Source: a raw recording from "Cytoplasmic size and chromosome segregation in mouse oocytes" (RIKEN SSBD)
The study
The authors artificially halve or double the cytoplasm of mouse oocytes, film controls alongside, and examine the acentrosomal spindle and the chromosomes during meiosis I.

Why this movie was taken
It is one of many raw recordings behind the comparison of cytoplasmic sizes, not chosen for what it shows. Whether this oocyte is halved, doubled or control was not recorded. Left panel: confocal fluorescence, maximum projection of 11 planes 4 µm apart; green (EGFP channel) is probably spindle microtubules and magenta (mCherry channel) probably chromosomes, both inferred, as the archive names no markers. Right panel: transmitted light, middle plane only. 0.119 µm per pixel, field 53 µm, so the whole cell may not fit. 200 frames, about 5.02 min apart, 0 to 1000 min; the stage at the first frame is not recorded. Whole-field jumps are probably the microscope re-centring. Smoothed, gamma 0.8, fixed contrast per channel, bleaching uncorrected; a weak channel can show mostly background. 19 frames are missing and black. Depth is lost in the projection.

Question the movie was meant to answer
How do the spindle and chromosomes behave over time in this oocyte, for comparison with oocytes of other cytoplasmic sizes?

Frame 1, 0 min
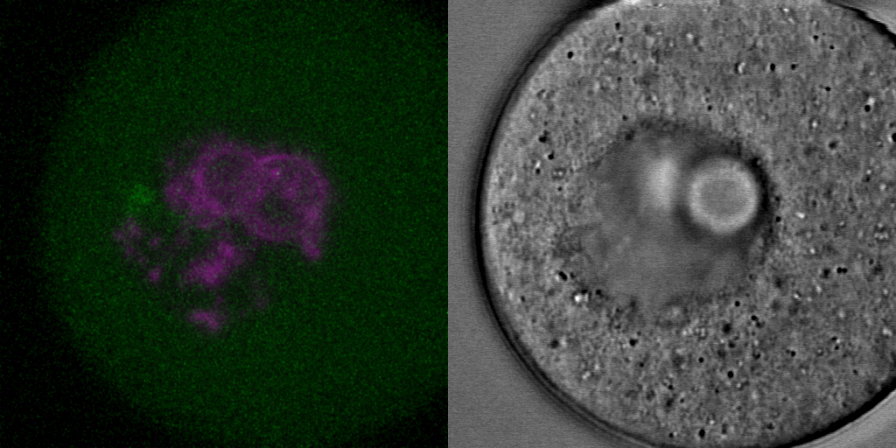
This mouse oocyte is still in late prophase I, with its germinal vesicle (the large oocyte nucleus) present as a clear region free of cytoplasmic granules. A prominent nucleolus is in focus inside it, and a second probably lies out of focus beside it. The presumed chromatin wraps two adjoining round bodies as rims, the surrounded-nucleolus arrangement known from fully grown oocytes, while other clumps lie elsewhere in the nucleus. No spindle has formed. The presumed microtubule signal is diffuse except for one faint focus near the nuclear edge, probably a microtubule-organizing centre. The nuclear border looks uneven, but the nucleus is poorly focused here, so this says little about how close breakdown is.

In other mouse oocytes, rising CDK1 activity dissolves this nucleus and condenses the bivalents. Lacking centrosomes, the cell builds microtubules around chromosomes and from many organizing centres, sorts them into two poles, aligns the bivalents, moves the spindle to the cortex and expels half of each bivalent into a polar body.

The experiment asks how cytoplasmic volume affects this assembly and the fidelity of segregation. The visible arc fits a cell about 57 µm across, smaller than the usual 70–80 µm and so perhaps halved, but the cropped view leaves this unsettled.

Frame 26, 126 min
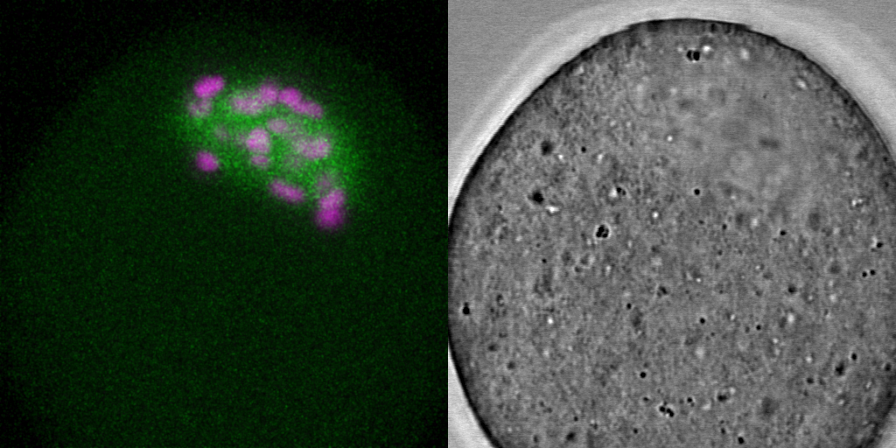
The oocyte has left prophase arrest and is in prometaphase I, building its spindle from a chromosome-centred microtubule mass. The nucleus kept a smooth border until 15 min and was gone, with its nucleoli, by 20 min. The chromatin then compacted into one tight cluster by 40 min, with only a faint microtubule focus in its notch. Microtubules surrounded it by 50 min and thickened by 60 min. The cluster loosened from about 60–75 min, and by 85 min separate bodies, probably bivalents, were spread over the growing mass. In other mouse oocytes RanGTP drives this chromosome-guided assembly, and microtubule forces push the arms outward.

The oocyte itself went from round to pear-shaped between 20 and 50 min, with the chromatin in its narrower end. Pressure from a neighbouring oocyte or active contraction could do this.

The mass has since elongated beside the cortex, with bivalents scattered along it, including both ends, and no metaphase plate. Elongation suggests bipolarization has begun, though poles are not clear and rotation in projection could mimic it. Its off-centre position may simply reflect where the nucleus broke down. The adjacent oocyte was further along at 40–60 min; recentring makes continuous tracking of this cell likely, not certain.

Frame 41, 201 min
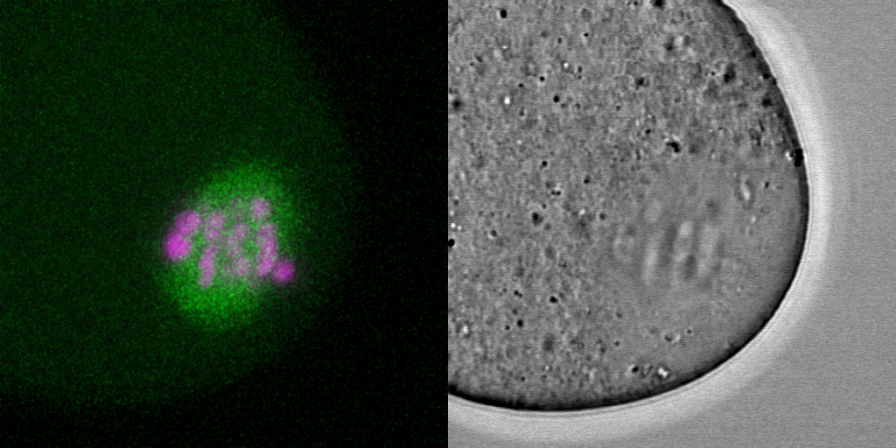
The oocyte has made its spindle bipolar and is now congressing its bivalents, reaching late prometaphase about three hours after nuclear breakdown. At 141 min the bivalents still lined the flanks and one end of the elongated microtubule mass. By 151–156 min microtubules extended beyond them at both ends, which supports the earlier reading of bipolarization. The bivalents then gathered into a broad equatorial band by 181–191 min. In other mouse oocytes, kinesin-5 sorts and slides antiparallel microtubules to elongate the spindle, while bivalents form a belt on the spindle surface (PMC12457643); the early flank positions fit that.

Several bivalents now stretch along the spindle axis, suggesting that homologous kinetochores are being pulled toward opposite poles, though kinetochores are unlabelled. The band remains about 10 µm deep, so alignment is incomplete. After its longest point at 151–156 min the spindle shortened in projection by about a quarter, to roughly 20 µm, by compaction or tilting. It lies roughly parallel to the nearby cortex, with no clear approach to it.

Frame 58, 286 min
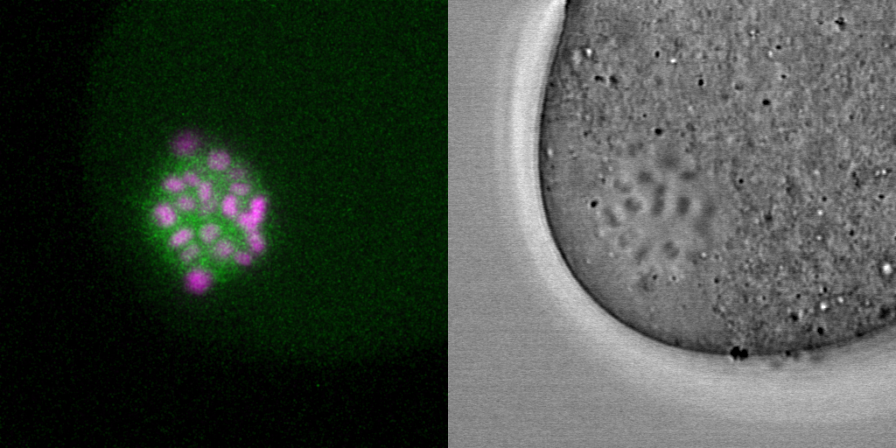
The oocyte is holding its bivalents in a metaphase I-like arrangement, now seen mostly down the spindle axis. Between 201 and 241 min the elongated spindle turned into a round profile, while stretched bivalents became compact dots, as expected when bivalents lying along the axis are viewed end-on. By 286 min nearly 20 separate bodies, close to the mouse complement of 20 bivalents, spread across about 13 µm. Many are sharp together in the single transmitted-light plane, suggesting that they lie at similar depth. Spindle collapse would be an alternative, but would not readily explain both features.

Whole-cell rolling or spindle rotation could cause the turn; tilting may therefore also explain some of the earlier apparent shortening. Two peripheral bivalents remain near the microtubule edge, but projection hides whether they are off the plate. The spindle edge now lies about 4.5–5 µm from the visible cortex, but its chromosomes stay about 13–14 µm deep, so there is no clear approach, and there is no visible anaphase; probably the anaphase-promoting complex remains restrained while attachments mature.

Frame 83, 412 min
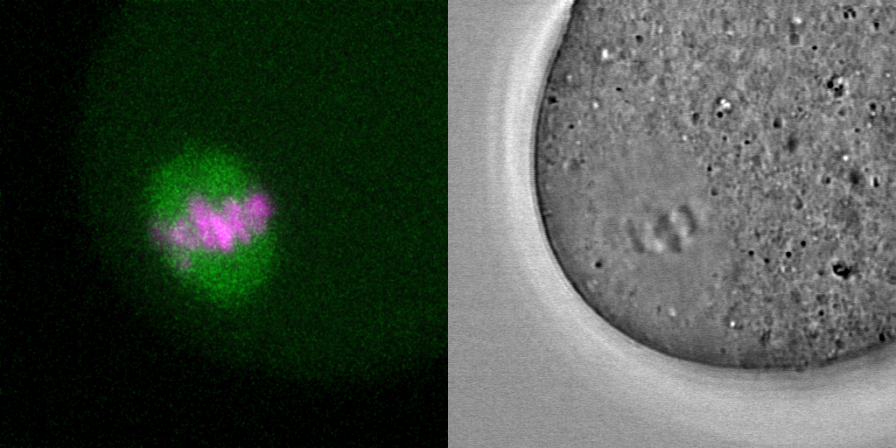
The oocyte is holding a bipolar metaphase I spindle and drawing its bivalents into a tighter plate, still without anaphase about 6.5 h after nuclear breakdown. Between 307 and 352 min the spindle turned back to side view, with microtubules on both sides of a chromosome band about 8–9 µm deep. This supports the end-on reading and argues against collapse.

Many bivalents are stretched along the spindle axis, as expected if homologous kinetochores are pulled toward opposite poles while chiasmata and arm cohesin hold them together. The band has since narrowed to roughly 6–7 µm, though the spindle also rocked, so some narrowing may be a change of view. A faint edge bivalent may still be misaligned.

The spindle is a broad barrel about 19 µm long, typical of acentrosomal poles. It remains 4–5 µm from the cortex, with no clear migration. Probably APC/C activity is still too low to trigger separase.

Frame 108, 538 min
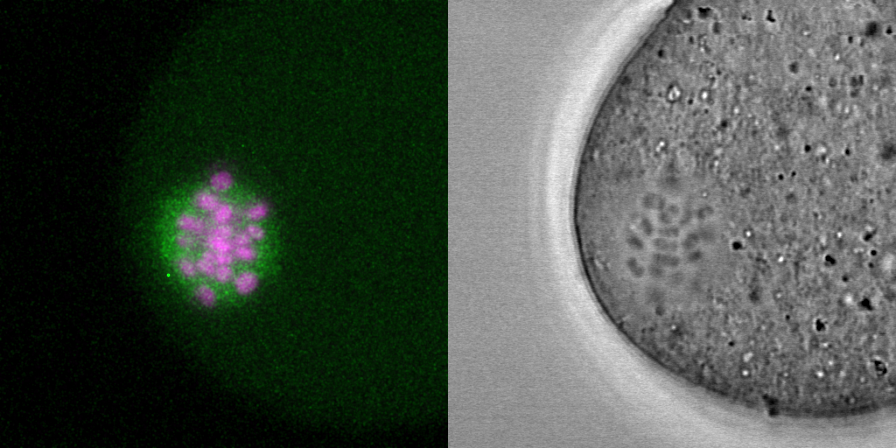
The oocyte still holds its intact metaphase I spindle, with no anaphase about 8.6 h after nuclear breakdown. In clean side view at 432 min the bivalents formed a band about 6–7 µm deep across a 19 µm spindle, supporting the earlier tightening; it did not clearly tighten further. The axis then swung from about 472 min, passed through oblique views, and is near end-on again by 538 min. Close to 20 paired bodies are visible, with no second set peeling away during the turn, so homologues are probably still joined by chiasmata. A few bivalents lie at the rim of the spindle, perhaps incompletely aligned.

The spindle now looks closer to the cortex: the gap from its edge narrowed in projection from about 5 to under 3 µm, and its chromosomes moved from about 13 to under 11 µm deep. In other mouse oocytes actin carries the spindle outward, but here whole-cell rolling could also explain it; turning end-on alone would hardly move the chromosome centre. Checkpoint signalling probably still restrains APC/C, though this timing alone does not prove delay.

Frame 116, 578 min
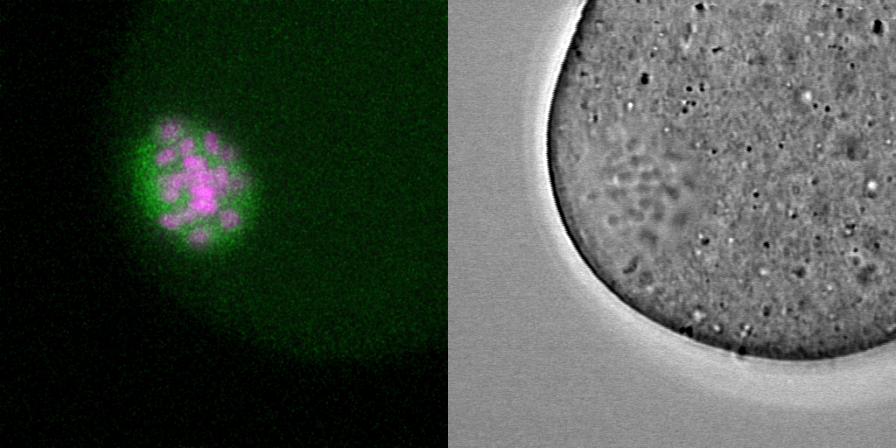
The oocyte still holds its metaphase I spindle, and its homologues are probably still paired about 9.3 h after nuclear breakdown. The spindle stays in end-on to oblique view. It wobbles so that the chromosome field looks elongated at 538 min, rounder at about 14 by 11 µm by 573 min, and slightly elongated again at 578 min. Close to 20 bodies remain, with no two sets moving apart. In this view, though, the start of anaphase could hide along the viewing axis.

The bivalents shift relative to one another between frames, probably through tilting plus small kinetochore-driven oscillations, and one or more remain at the microtubule rim.

The gap to the nearest visible cortex holds at about 3 µm, so the earlier narrowing has lasted rather than reversed, but it does not close further. This fits a small outward shift that has now stopped, though rolling that brought the spindle toward the visible edge would look the same. In other work, reducing oocyte cytoplasm strengthens the spindle checkpoint, but this cell's size class is unknown, and continued metaphase at this time is not unusual.

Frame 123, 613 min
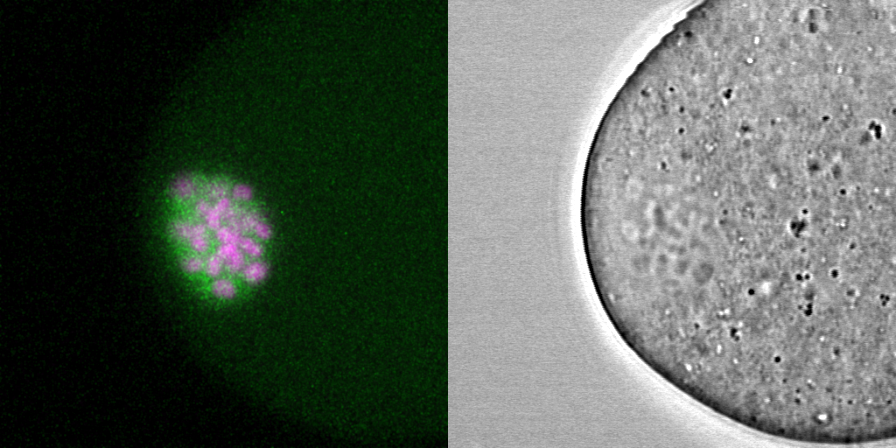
The oocyte is still holding its metaphase I plate, about 9.9 h after nuclear breakdown, with no visible anaphase. About 20 bodies remain in one field, roughly 11 by 14 µm. The microtubules that extended to one side at 578 min surround the chromosomes more evenly by 603–608 min, so the spindle has probably turned more fully end-on.

The plate now looks better ordered than the last view allowed. At 603 min most bivalents appear bright together in transmitted light, and at 608 min mostly dark together. This focus-dependent reversal suggests that they lie at similar depth; the mixture at 613 min fits a slight tilt. Synchronous separation along the viewing axis would probably bring two overlapping sets into projection, which is not evident, though early anaphase cannot be excluded.

The spindle stays about 3–4 µm from the nearest cortex, with no net approach. Chiasmata and cohesin probably still hold homologues against kinetochore tension while APC/C activity remains insufficient to activate separase.

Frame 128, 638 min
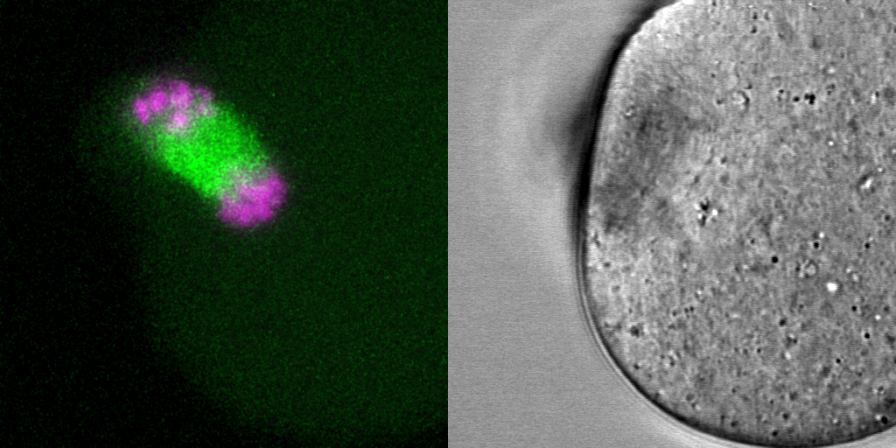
The oocyte has entered anaphase I, about 10 h after nuclear breakdown, and is pulling its presumed homologues apart. The chromosomes remained one field at 618 min as the spindle turned toward side view. By 628 min they formed two parallel sets about 6 µm apart, with microtubules still beyond both, and by 633 min the sets were about 16 µm apart. This synchrony fits abrupt APC/C activation: securin and cyclin B are destroyed, and separase cuts arm cohesin to release chiasmata.

Microtubules now concentrate between the sets and have dwindled beyond them, so sliding in this central spindle probably drives much of the separation. At 638 min the sets look only about 14 µm apart, probably because the spindle tilts out of the plane rather than because they draw together. The midzone becomes brighter and narrower and the sets compact. Trailing bodies largely rejoin, with no obvious laggard left mid-spindle.

The cortex bulges in two lobes beside the outer set at 633 min, starting polar body extrusion, as the spindle axis swings from nearly parallel to the cortex to pointing into the bulge. No completed furrow is visible. In other mouse oocytes, loss of CDK1 activity at anaphase sets off actin that pushes the spindle into the cortex and makes it protrude (PMC6168559); that would fit here, although rolling may contribute to the swing.

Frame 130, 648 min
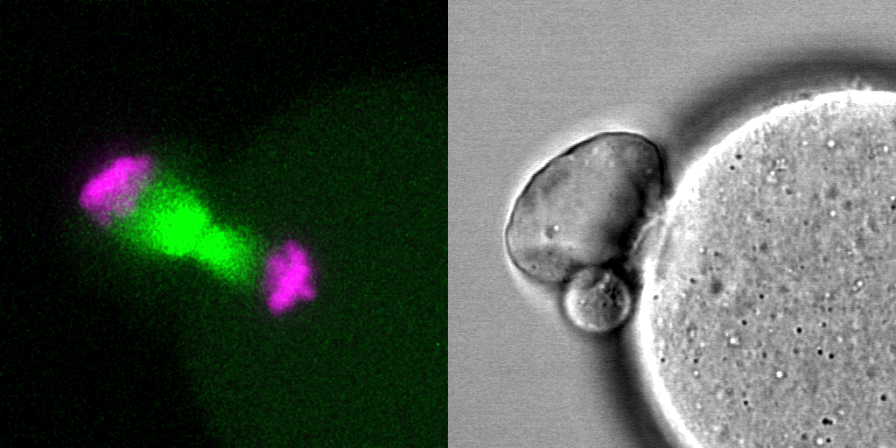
The oocyte has moved through late anaphase I and is cutting off its first polar body, about 10.5 h after nuclear breakdown. One chromosome set lies inside the polar body, roughly 20 by 15 µm, and its partner lies inside the oocyte, about 10 µm from the cortex. The sets went from about 14 µm apart in projection at 638 min to 18 µm at 643 min and 23–24 µm at 648 min, though less tilt probably adds to the gain.

The spindle has also moved outward as a whole. Its middle lay about 10 µm inside the visible cortex at 628 min, and now lies at the oocyte surface. That late shift places the midzone where the cell is pinching and keeps the polar body small, as in other mouse oocytes after anaphase onset (PMC6168559).

The midzone microtubules narrowed at 643 min and now have a distinct waist where polar body meets oocyte. An actomyosin ring is probably squeezing them into a midbody there. They still run through the neck, so abscission looks incomplete. The retained set has a microtubule-poor gap beside it, and no laggard is visible.

A separate sphere of about 8 µm, first seen at 643 min, sits beside the neck and lacks obvious chromosome signal; it may be a cortical bleb or fragment, perhaps rolled into view.

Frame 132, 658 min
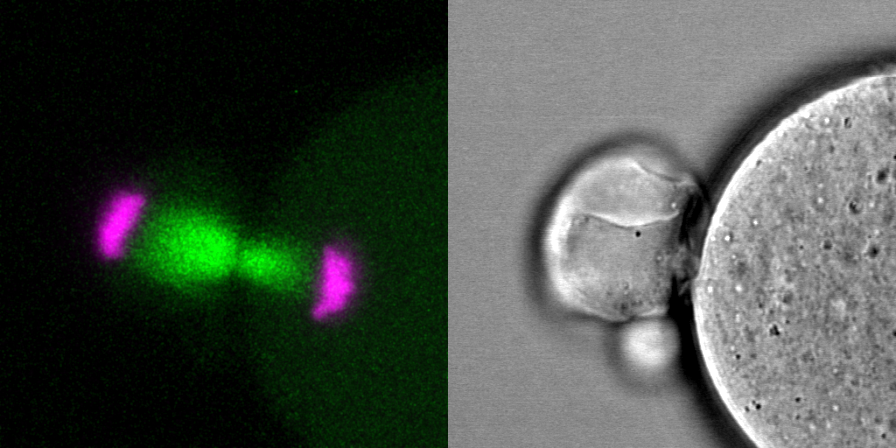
The oocyte is now in telophase I, squeezing the central spindle into a probable early midbody where the polar body joins it. The waist seen at 648 min has sharpened into a narrow, dimmer constriction. It splits the presumed microtubules into a broad, diffuse mass in the polar body and a smaller, slimmer bundle in the oocyte. An actomyosin ring would explain this, although a dense antiparallel overlap that excludes the probe could also look dim. Abscission cannot be judged: the two halves still nearly meet, and material spans the neck.

Separation is slowing: the chromosome sets moved from about 23 to 25.5 µm apart by 653 min, then to only about 26.5 µm, so anaphase B is probably ending as the midzone is pinched. Each set now forms a compact bar across the axis, through packing, a more edge-on view or both, with no laggard visible.

The polar body looks rounder, with a fold or lobe boundary across it. The small neighbouring sphere has left focus, so the polar body complex probably rolled.

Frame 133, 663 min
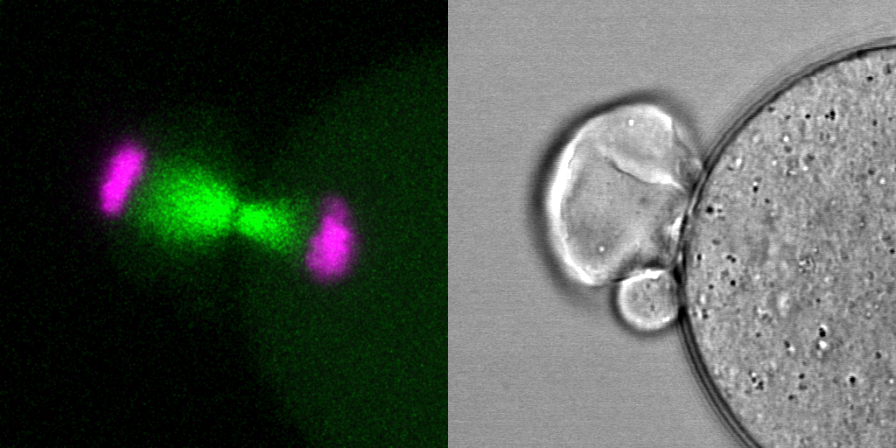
The oocyte has stopped separating its chromosome sets and is refining the connection between itself and the polar body. The sets remain about 26 µm apart, so anaphase B has probably ended.

The presumed midzone microtubules now converge more tightly on the neck from both sides. The oocyte-side half has become brighter and more cone-shaped beside the constriction, giving a bow tie with a thin dim gap at the cell boundary. Ring contraction probably gathers the bundles there. A protein-dense midbody core that excludes the probe would explain the persistent gap, but severed microtubules could look similar, so abscission remains unproven.

The retained set looks broader, with a fainter extension at one end. Tilting probably explains this better than decondensation over five minutes, and the outer set stays compact.

The small sphere is sharp again, with granules inside and no obvious chromosomes, so it is probably a cytoplasmic fragment. Because the oocyte's granules also changed focus, its earlier blurring was probably a focal shift rather than rolling.

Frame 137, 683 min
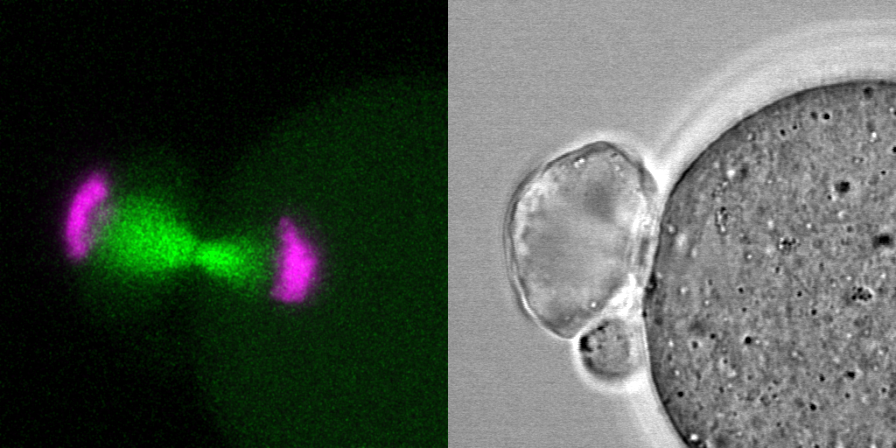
The oocyte is holding in telophase I, with anaphase B finished and the neck to the polar body maturing. The chromosome sets stay about 26 µm apart throughout, which supports the earlier call that separation had ended.

The microtubule bow tie persists. Its polar-body half, blunt at 663 min, now tapers into the neck, probably because the contractile ring keeps gathering antiparallel bundles into a midbody. The dim gap varies from frame to frame and signal still reaches it from both sides, so abscission remains unproven.

Both sets now look cupped toward the midzone, perhaps because their edges trail their centres, though tilt could contribute. The retained set's extension changes shape and merges back by 683 min, favouring tilt over decondensation. Neither set visibly swells, as expected in mouse oocytes, which go to meiosis II without rebuilding a nucleus. No second spindle is evident yet.

The polar body's fold disappears by 683 min, leaving a smoother outline. Its lobes may have merged as cortical tension evened out, but rolling or the focal shift could also hide it.

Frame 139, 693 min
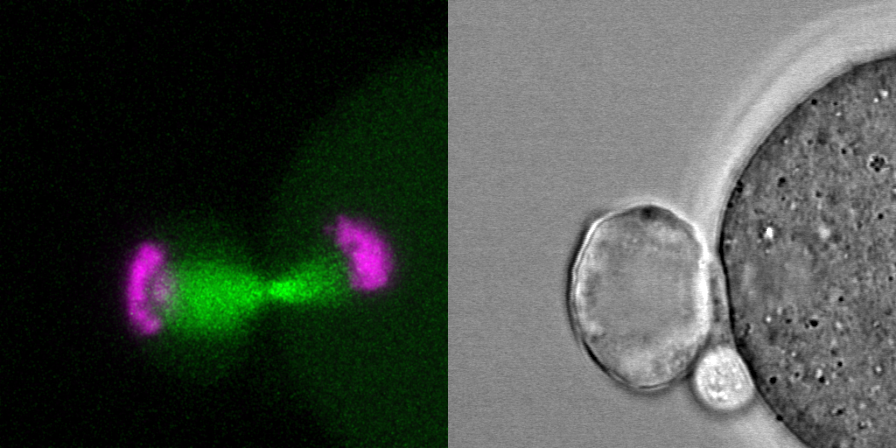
The oocyte stays in telophase I, still joined to its polar body by the constricted midzone, about 11 h after nuclear breakdown. Its chromosome sets remain roughly 26 µm apart, so anaphase B has not resumed. Presumed microtubules form a dense knot just inside the oocyte, probably held together by antiparallel crosslinkers. The gap at the neck is no wider than before and signal nearly spans it by 693 min, giving no sign of abscission.

The whole division axis turns by about 20° as the oocyte and polar body shift together, and the midzone bends slightly more at the neck. This looks like rolling with some flexing there, not renewed spindle movement.

The polar-body set keeps its cupped shape through the turn, with fainter chromatin inside the curve, so tilt alone is a less likely explanation. The polar body remains smooth and looks rounder, consistent with evening cortical tension, though focus changed too. No second spindle is evident.

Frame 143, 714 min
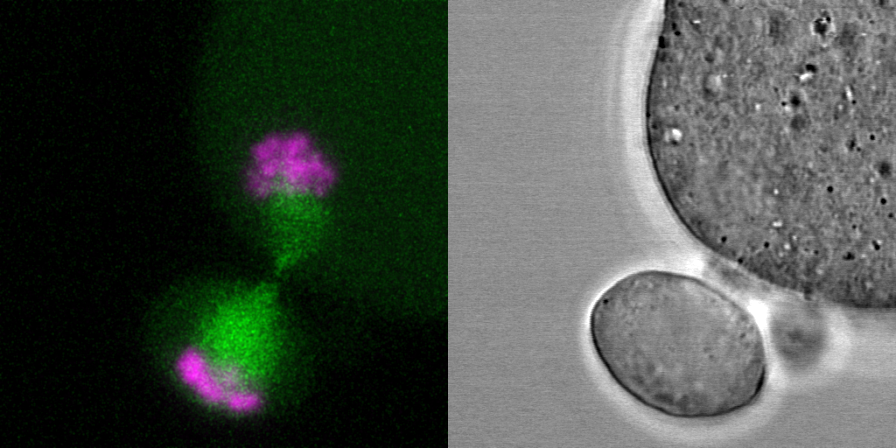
The oocyte is probably starting to take apart its half of the midzone as it leaves telophase I. Presumed microtubule signal in the oocyte half falls by roughly a third from 693 to 714 min, and the dense knot beside the neck fades from 704 min. By 714 min the remaining microtubules form a dimmer fan, widest next to the retained chromosomes, while the polar-body half stays as bright as before. In other mouse oocytes such microtubules are reused or replaced as CDK1 activity rises and the meiosis II spindle assembles, but no second spindle is visible here.

The retained set changes from a compact curved bar to a broader, dimmer, lumpy cluster of about 10 µm. Its chromosomes may be loosening from one another, but a more face-on view would look similar. The division axis swings about 60°, with polar body and fragment moving round together, so rolling or tilt could explain part of both changes.

The sets lie about 27–28 µm apart, a slight gain that came with the turn and is probably a change of tilt, so separation has ended. Signal at the neck has thinned to a faint gap by 714 min. A protein-dense midbody also leaves a microtubule-free gap (PMC10654508), so abscission remains unproven.

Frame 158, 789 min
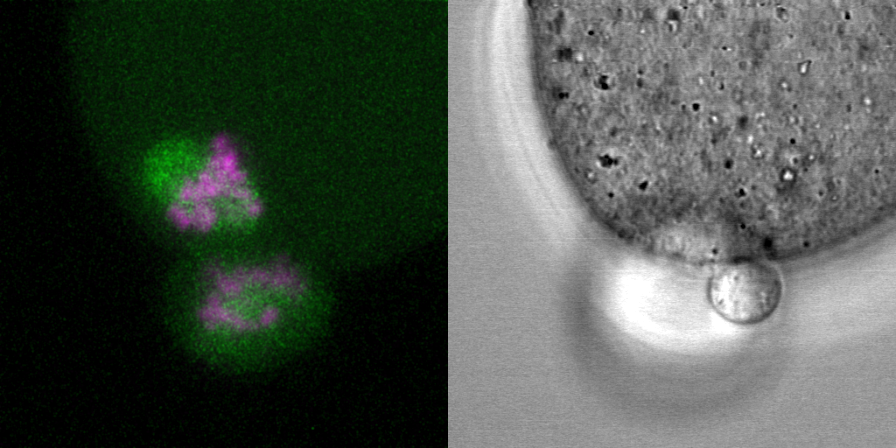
The oocyte has gone straight from telophase I into building its meiosis II spindle, with no nucleus reforming between divisions. By 729 min the midzone bow tie is gone and the retained chromosomes sit as separate bodies over a compact new microtubule mass of about 10 µm, so they were indeed loosening at 714 min. With that strut gone, the two chromosome sets come back from about 26 µm apart at 719 min to 18–19 µm by 729 min, mainly as the polar-body set leaves the far wall for the middle of its cell. The oocyte's mass stays round until about 749 min and widens by 754 min. From 764 to 774 min it elongates to roughly 17–19 µm, with a dense microtubule cap beyond the chromosomes at one end, as bipolarization would produce. By 789 min the chromosomes gather into a tighter, irregular cluster, probably beginning congression, though tilt could contribute and the other pole remains faint. Rebounding CDK1 activity and chromosome-guided nucleation probably drive this second assembly.

The polar body's chromosome bar also opens, into separate clumps by 769 min and then two dim groups or a ring. Its microtubules spread through most of its cytoplasm without a clear bipolar spindle. No microtubule bridge remains visible, but in other mouse oocytes midbody arms persist and abscission seems to wait until the metaphase II spindle has formed (PMC10654508), so the cells may still be joined.

